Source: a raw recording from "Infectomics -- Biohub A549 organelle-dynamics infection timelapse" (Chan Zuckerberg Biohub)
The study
Live human lung adenocarcinoma A549 cells carrying fluorescent reporters are imaged in 3D over time on Mantis, a combined label-free and light-sheet fluorescence microscope. With this marker pair, 81 fields were filmed in each of three conditions: uninfected, dengue virus (MOI 5) and Zika virus (MOI 5).

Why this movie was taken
It is one of the 81 Zika fields (well B4), part of a systematic collection for comparing conditions; it was not chosen for what it shows and may be uneventful. Left: fluorescence, green = CAAX-mScarlet (plasma membrane), magenta = H2B-IFP (nucleus). Right: label-free phase of the same field, one plane. No channel reports which cells are infected. 11 frames, 120 min apart, from 5 h to 25 h after infection (taking the archive's 'hours post perturbation' as the first frame); virus addition is not filmed. 0.260 µm per pixel. Fluorescence is a projection that may not span the full cell depth, shown with gamma 0.7 and fixed contrast; the brightest parts can saturate. Bleaching, drift and focus are uncorrected. Fields of one well can overlap, so they are not independent replicates.

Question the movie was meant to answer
What, if anything, changes in the shape, membrane, nuclei, number and arrangement of the cells between 5 and 25 h after Zika virus infection?

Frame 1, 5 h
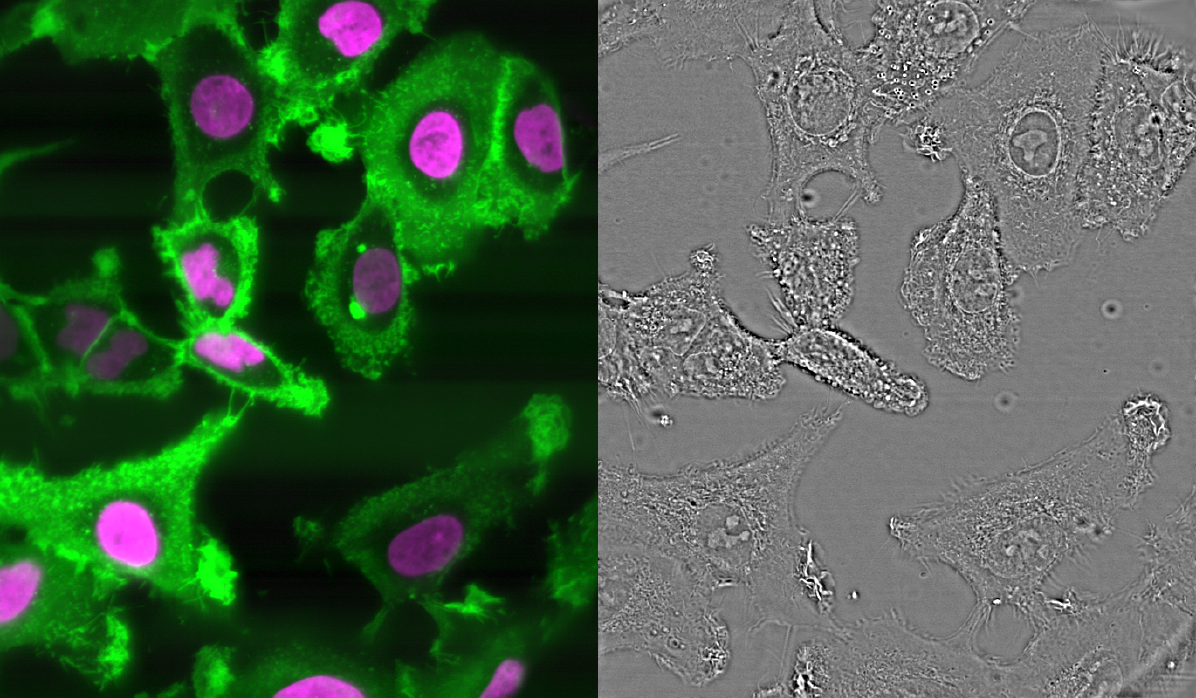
These A549 cells are lung epithelial tumour cells growing as a loose, unfinished sheet, so each one balances adhesion to its neighbours against crawling and dividing. CAAX-mScarlet is held by its lipid tail mainly on the inner face of the plasma membrane, and H2B-IFP sits in chromatin, so together they report cell outline and nuclear form. Zika virus enters by endocytosis and, in other work, rebuilds the ER around the nucleus into replication sites, sometimes followed by vacuolation, rounding and death. The movie asks whether any of this reaches cell shape, nuclei or number by 25 h. At 5 h probably little viral product has accumulated, and nothing here marks which cells are infected.

The cells look healthy and active: most are flat and well spread, with membrane-rich ruffles at their tips, thin fibres bridging gaps, and nucleoli visible in phase within intact nuclei. Two pairs of small cells have lobed nuclei of matching H2B level, one pair separated by a straight shared membrane; they are probably recent sisters, though no division was seen. None is rounded in mitosis or fragmenting. One cell near the top holds many refractile vesicles, and another has bright CAAX-positive bodies beside its nucleus, probably endocytic membrane; neither is specific to infection.

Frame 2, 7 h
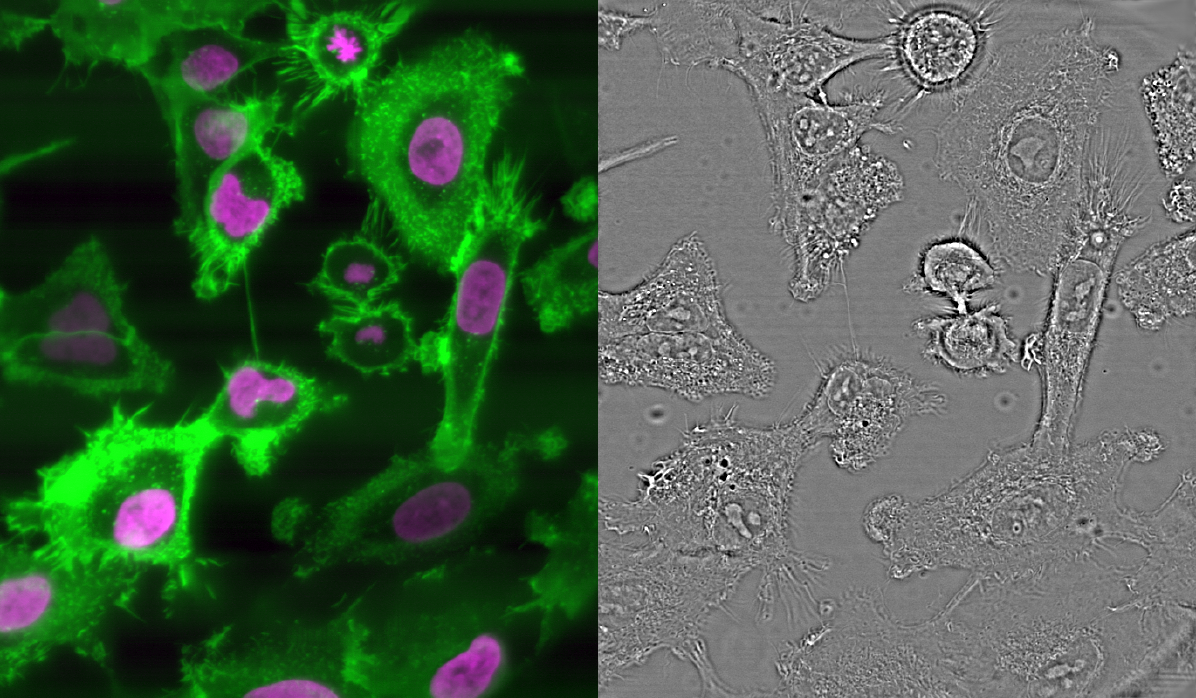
The population is proliferating hard, so at 7 h any Zika effect has not stopped the cells from entering or completing mitosis. The cell that carried bright CAAX-positive bodies has very probably divided: in its place sit two small rounded daughters with compact, dim H2B masses, joined by a narrow phase-dense neck, which fits late cytokinesis. The vesicle-rich cell near the top has apparently rounded up, with condensed, star-shaped chromatin typical of prometaphase or metaphase, and retraction fibres anchoring it to its old footprint. Neither feature was therefore a sign of imminent death. Just beside it, two smaller nuclei now replace one large round one, probably another division missed between frames.

The small cells with lobed nuclei have crawled apart, leaving a thin membrane strand between them. It could be a late bridge between sisters or a stretched adhesion; their nuclei remain lobed. A slender cell now stretched beside the daughters probably migrated from the upper right. No cell is visibly dying.

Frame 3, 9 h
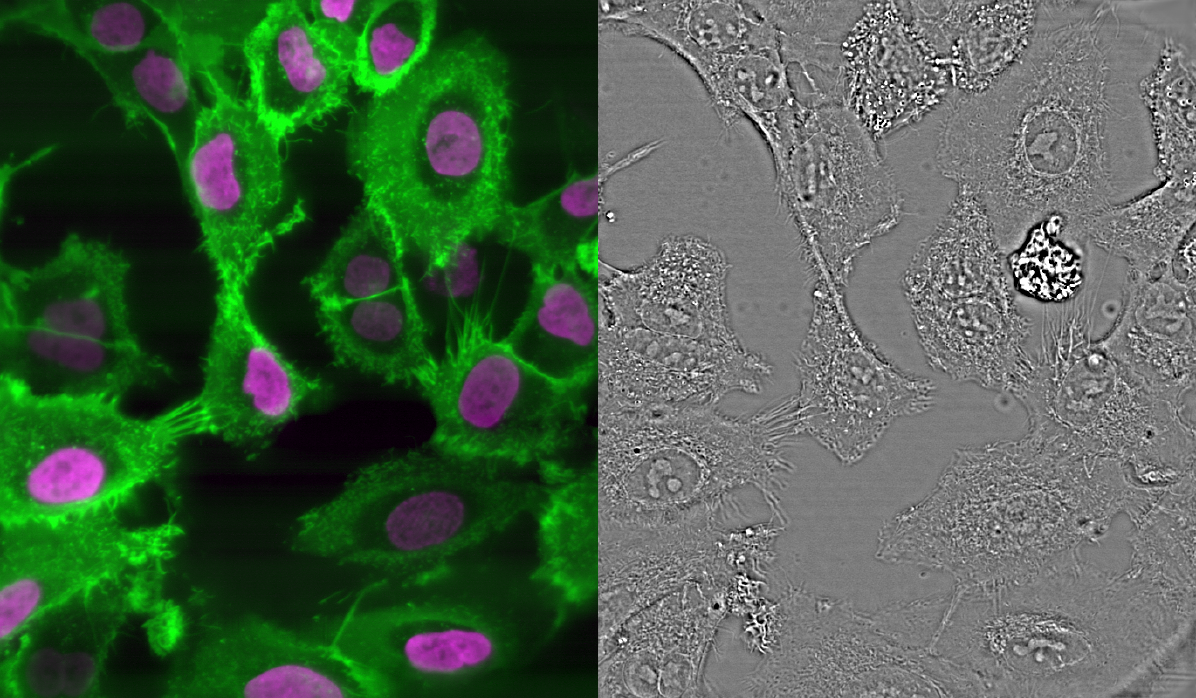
Two divisions have run to completion, so the cell cycle is still turning over at 9 h. The daughters seen in late cytokinesis have flattened and share one straight membrane, and their H2B has decondensed into round, dim nuclei. The metaphase cell at the top has been replaced by two neighbours with intact interphase nuclei, very probably its daughters, still rough and membrane-rich as they respread.

Migration continues. The slender cell has shortened and widened toward the lower cells, leaving a fan of retraction fibres behind it. The membrane-bright cell has spread, and parallel fibres now tie it to the small cell it is pulling away from. That cell and its former partner meet again through a broad process, and their nuclei are less lobed, so the lobes were probably transient.

Beside the new daughters sits a shrunken, highly refractile granular body with faint H2B, probably a dying cell. Since no tracked cell is clearly missing, it may have drifted in, and a single death does not implicate Zika.

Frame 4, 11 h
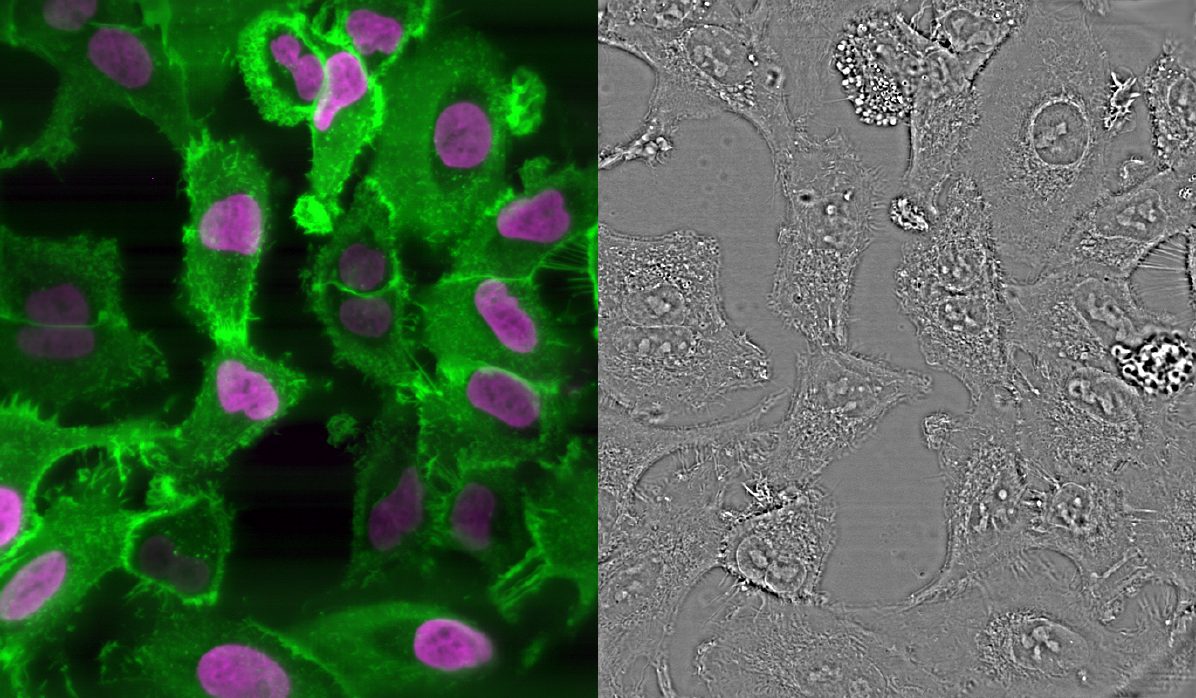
Zika exposure has still not closed the cell cycle by 11 h. The spindle-shaped cell with one large nucleus in the lower centre has very probably divided between frames: two smaller nuclei of similar H2B level now occupy its place in already flattened cells. The earlier daughters remain side by side across their shared membrane.

Migration is rearranging the sheet. A neighbour has moved into the gap that retraction fibres spanned at 9 h, while the membrane-bright cell has withdrawn and released its parallel fibres. A very dim-H2B cell now beside it has crawled in from the lower left. It holds two touching nuclei inside one outline, with no CAAX wall between them, so it is probably binucleate, as after a failed cytokinesis.

At the top, one presumed daughter has a bent nucleus and a margin packed with CAAX-lined bubbles. Their peripheral position suggests blebs or macropinosomes rather than perinuclear, ER-derived Zika vacuoles, but the label cannot decide. Its neighbour has a squeezed nucleus and a long process ending in a membrane-rich knob.

The granular body has shifted roughly 40 µm across its neighbours and keeps only a faint patch of H2B, which fits loosely attached remains of a dead cell.

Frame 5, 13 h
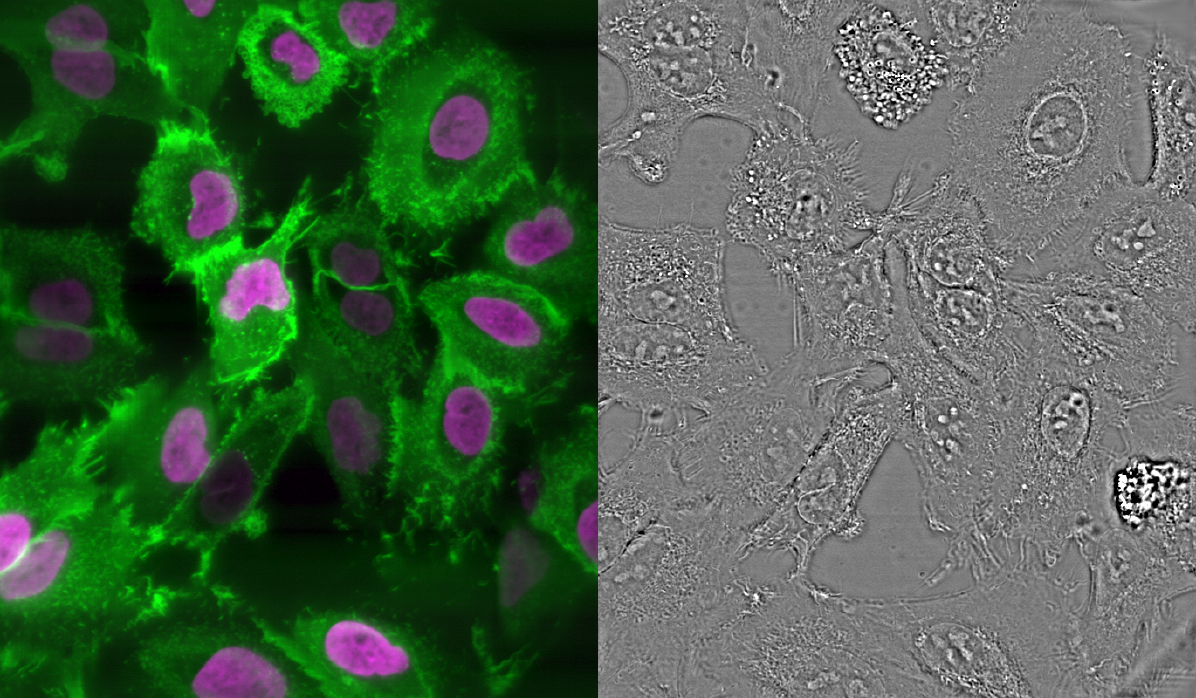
Migration dominates this interval, and no cell shows mitotic figures. The cell with the squeezed nucleus has left its blebbed neighbour and probably crawled down toward the centre: a cell with similarly bright H2B now sits there, its nucleus deeply indented and a thin process trailing back toward its old position. It presses against the upper central cell along a membrane-rich, interdigitated contact. Alternatively, the cell formerly below has been drawn upward along its existing contact, but that leaves the squeezed-nucleus cell unaccounted for.

The blebbed cell, now nearly isolated, carries refractile bubbles around almost its whole margin, many with CAAX-lined rims. Its nucleus is bent but not fragmented. Such extensive, persistent bubbling could reflect strong cortical contraction, macropinocytosis or early stress; the CAAX rims favour plasma membrane over ER-derived vacuoles.

The lower-centre presumed sisters have apparently separated, while the dim central pair still shares its membrane. The dense granular body persists. One abnormal cell is not a population-wide Zika effect.

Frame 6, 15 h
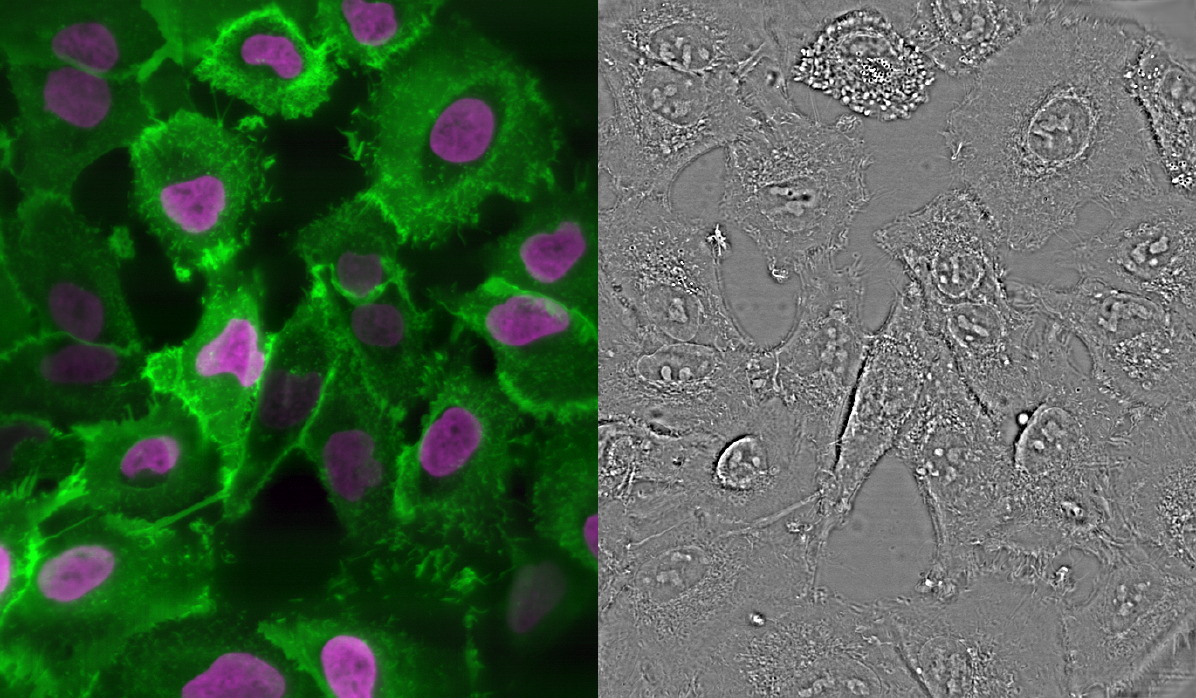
Migration again reshapes the sheet, with no clear mitotic figure and no cell visibly dying. The bright-H2B cell has broken its interdigitated contact with the upper central cell, leaving membrane-rich tufts on that cell's facing edge, and has moved down. The dim-H2B cell has crawled up into the space beside it, drawn out into a wedge with a thin tail. Its two nuclei now overlap as one grooved, mottled mass; this could be squeezing, or chromatin beginning to condense before mitosis. The bright nucleus is creased but not condensed, probably from crawling and crowding. The upper dim sister now reaches the large flat cell while keeping its shared membrane.

A cell at lower left has newly acquired a crescent nucleus around an H2B-free hollow. The sharpest phase edge follows the outer side of the nucleus, probably because it bulges upward, and the hollow holds granular material. A nucleus folded around organelles or engulfed material therefore fits better than a clear fluid vacuole, although a vacuole, which Zika can cause in other cells, is not excluded.

The bubbled cell survives with its bubbles and has spread sideways. The granular body has left its place, supporting loosely attached remains.

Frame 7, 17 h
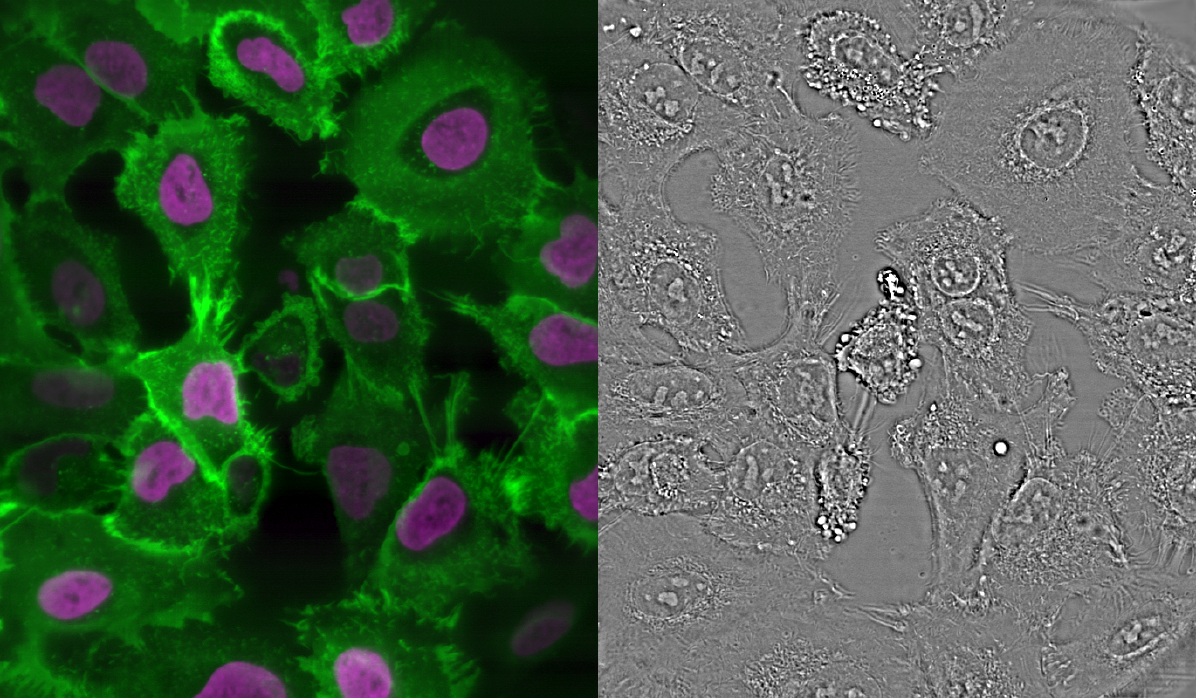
The dim-H2B cell that carried two nuclei has become two small, compact cells with similarly faint H2B, joined in phase by parallel strands that fit membrane fibres left as cells pull apart. Mitosis missed between frames is the likeliest route, but because two nuclei were already there, late separation without a new mitosis is also possible. Both cells have rough, refractile margins; the upper one is blebbed and its nucleus is split into lobes, as can follow an abnormal division. Chromatin is not condensed, which favours respreading over apoptosis, although stress remains possible. A refractile body touching the upper cell holds H2B about twice as bright as theirs: compact chromatin, either earlier remains or a fragment lost in the separation.

Elsewhere, cells pull on the sheet as they move. Two cells on the right have retreated, leaving long retraction fibres and wider gaps, while the upper central cell has rejoined the bright-H2B cell through thick membrane-rich bundles. Another faint-H2B cell has spread in from the left edge, its nucleus curved around CAAX puncta. The neighbouring crescent-nucleus cell has lost its hollow and keeps only an indented nucleus, so that feature was transient. The bubbled upper cell persists, its nucleus intact.

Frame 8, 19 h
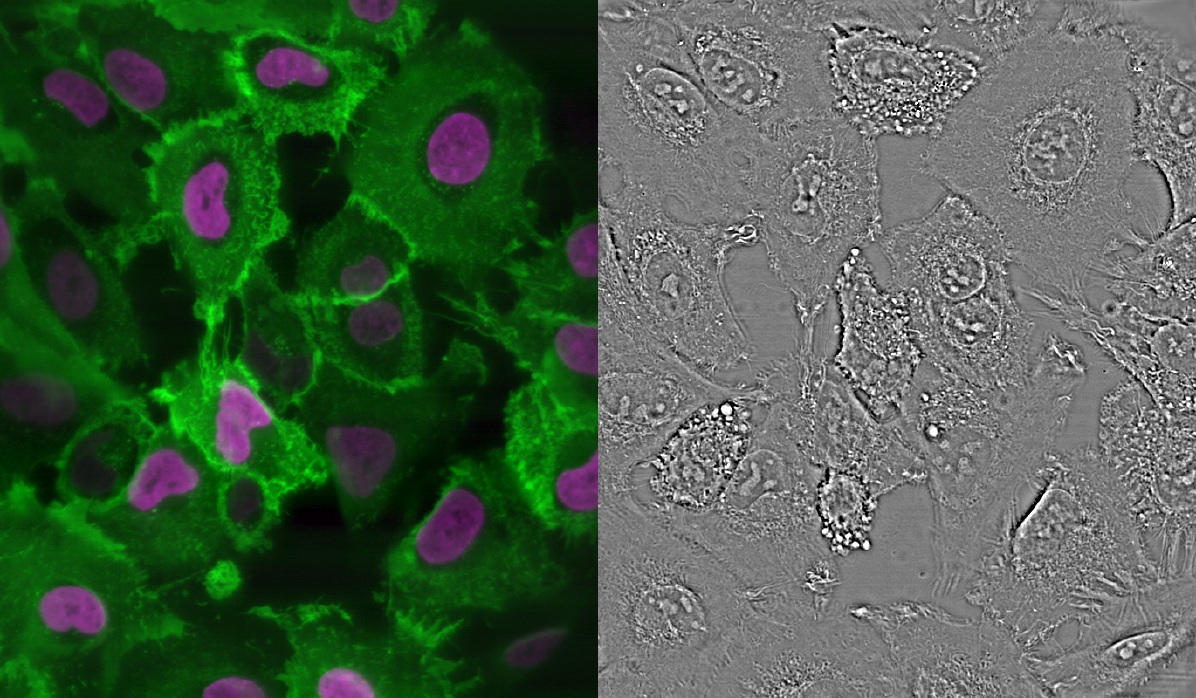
The upper of the two compact faint-H2B cells is respreading, which favours recovery from its separation over death. It has lengthened into the gap between the upper central cell and the dim sister pair, although its surface stays granular and its nucleus, nearly twice its 17 h area, curves around CAAX-positive puncta, probably endocytic membrane. Its presumed sister remains small and beaded, and the bright-H2B cell has pushed a broad, ruffled protrusion between them, its nucleus now deeply cleft, probably by squeezing.

The faint-H2B cell at lower left, flat at 17 h, has contracted into a highly refractile, bubbly cell with internal CAAX puncta. This could be premitotic rounding, retraction or early stress, including a viral effect, but its chromatin is neither condensed nor visibly fragmented.

Elsewhere the upper central cell's thick bundles have stretched into thin strands. CAAX-rich debris without a nucleus lies below the group, probably membrane shed by a retracting cell. The bubbled upper cell persists with an intact nucleus, and no mitotic figure is visible.

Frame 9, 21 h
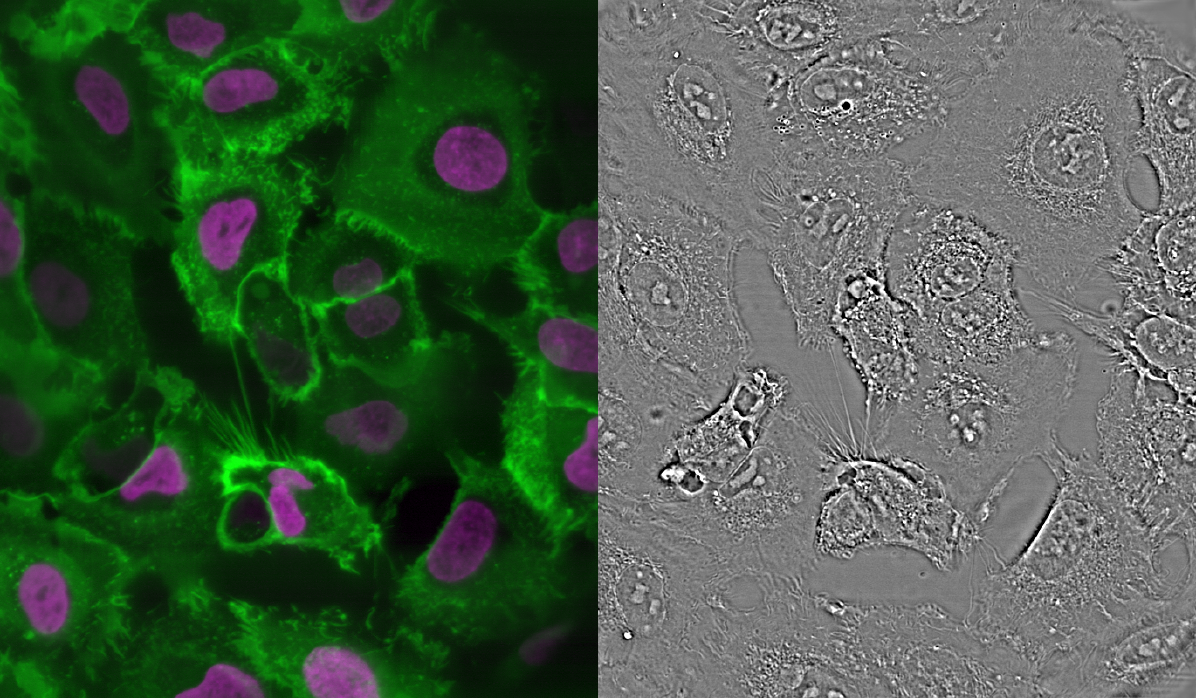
The stressed-looking cells mostly persist rather than die, and no mitotic figure is visible. The bubbled upper cell has flattened and lost nearly all its refractile margin while its nucleus stays intact, so its long-lasting bubbling was reversible and not a death programme. It now carries one sharply round, phase-dark body about 2 µm wide beside the nucleus, which fits a fluid vacuole; whether it is endocytic or ER-derived is unknown.

The bright-H2B cell has let go of the upper central cell and pulled downward, leaving a fan of retraction fibres. Its nucleus is bent into two lobes against the small faint-H2B cell, which now sits smooth and round in a continuous membrane rim at its flank. This could be tight wrapping, or an early cell-in-cell engulfment, which the projection cannot separate. The other presumed sister has a smoother oval CAAX outline, but phase still shows large refractile bodies crowded at one end.

The lower-left faint-H2B cell has spread again with one crescent nucleus, arguing against premitotic rounding. It keeps CAAX puncta and large phase-bright vacuoles at its ends, so stress, possibly viral, remains open. Its edge presses into the neighbour's nucleus, creasing it into a wedge.

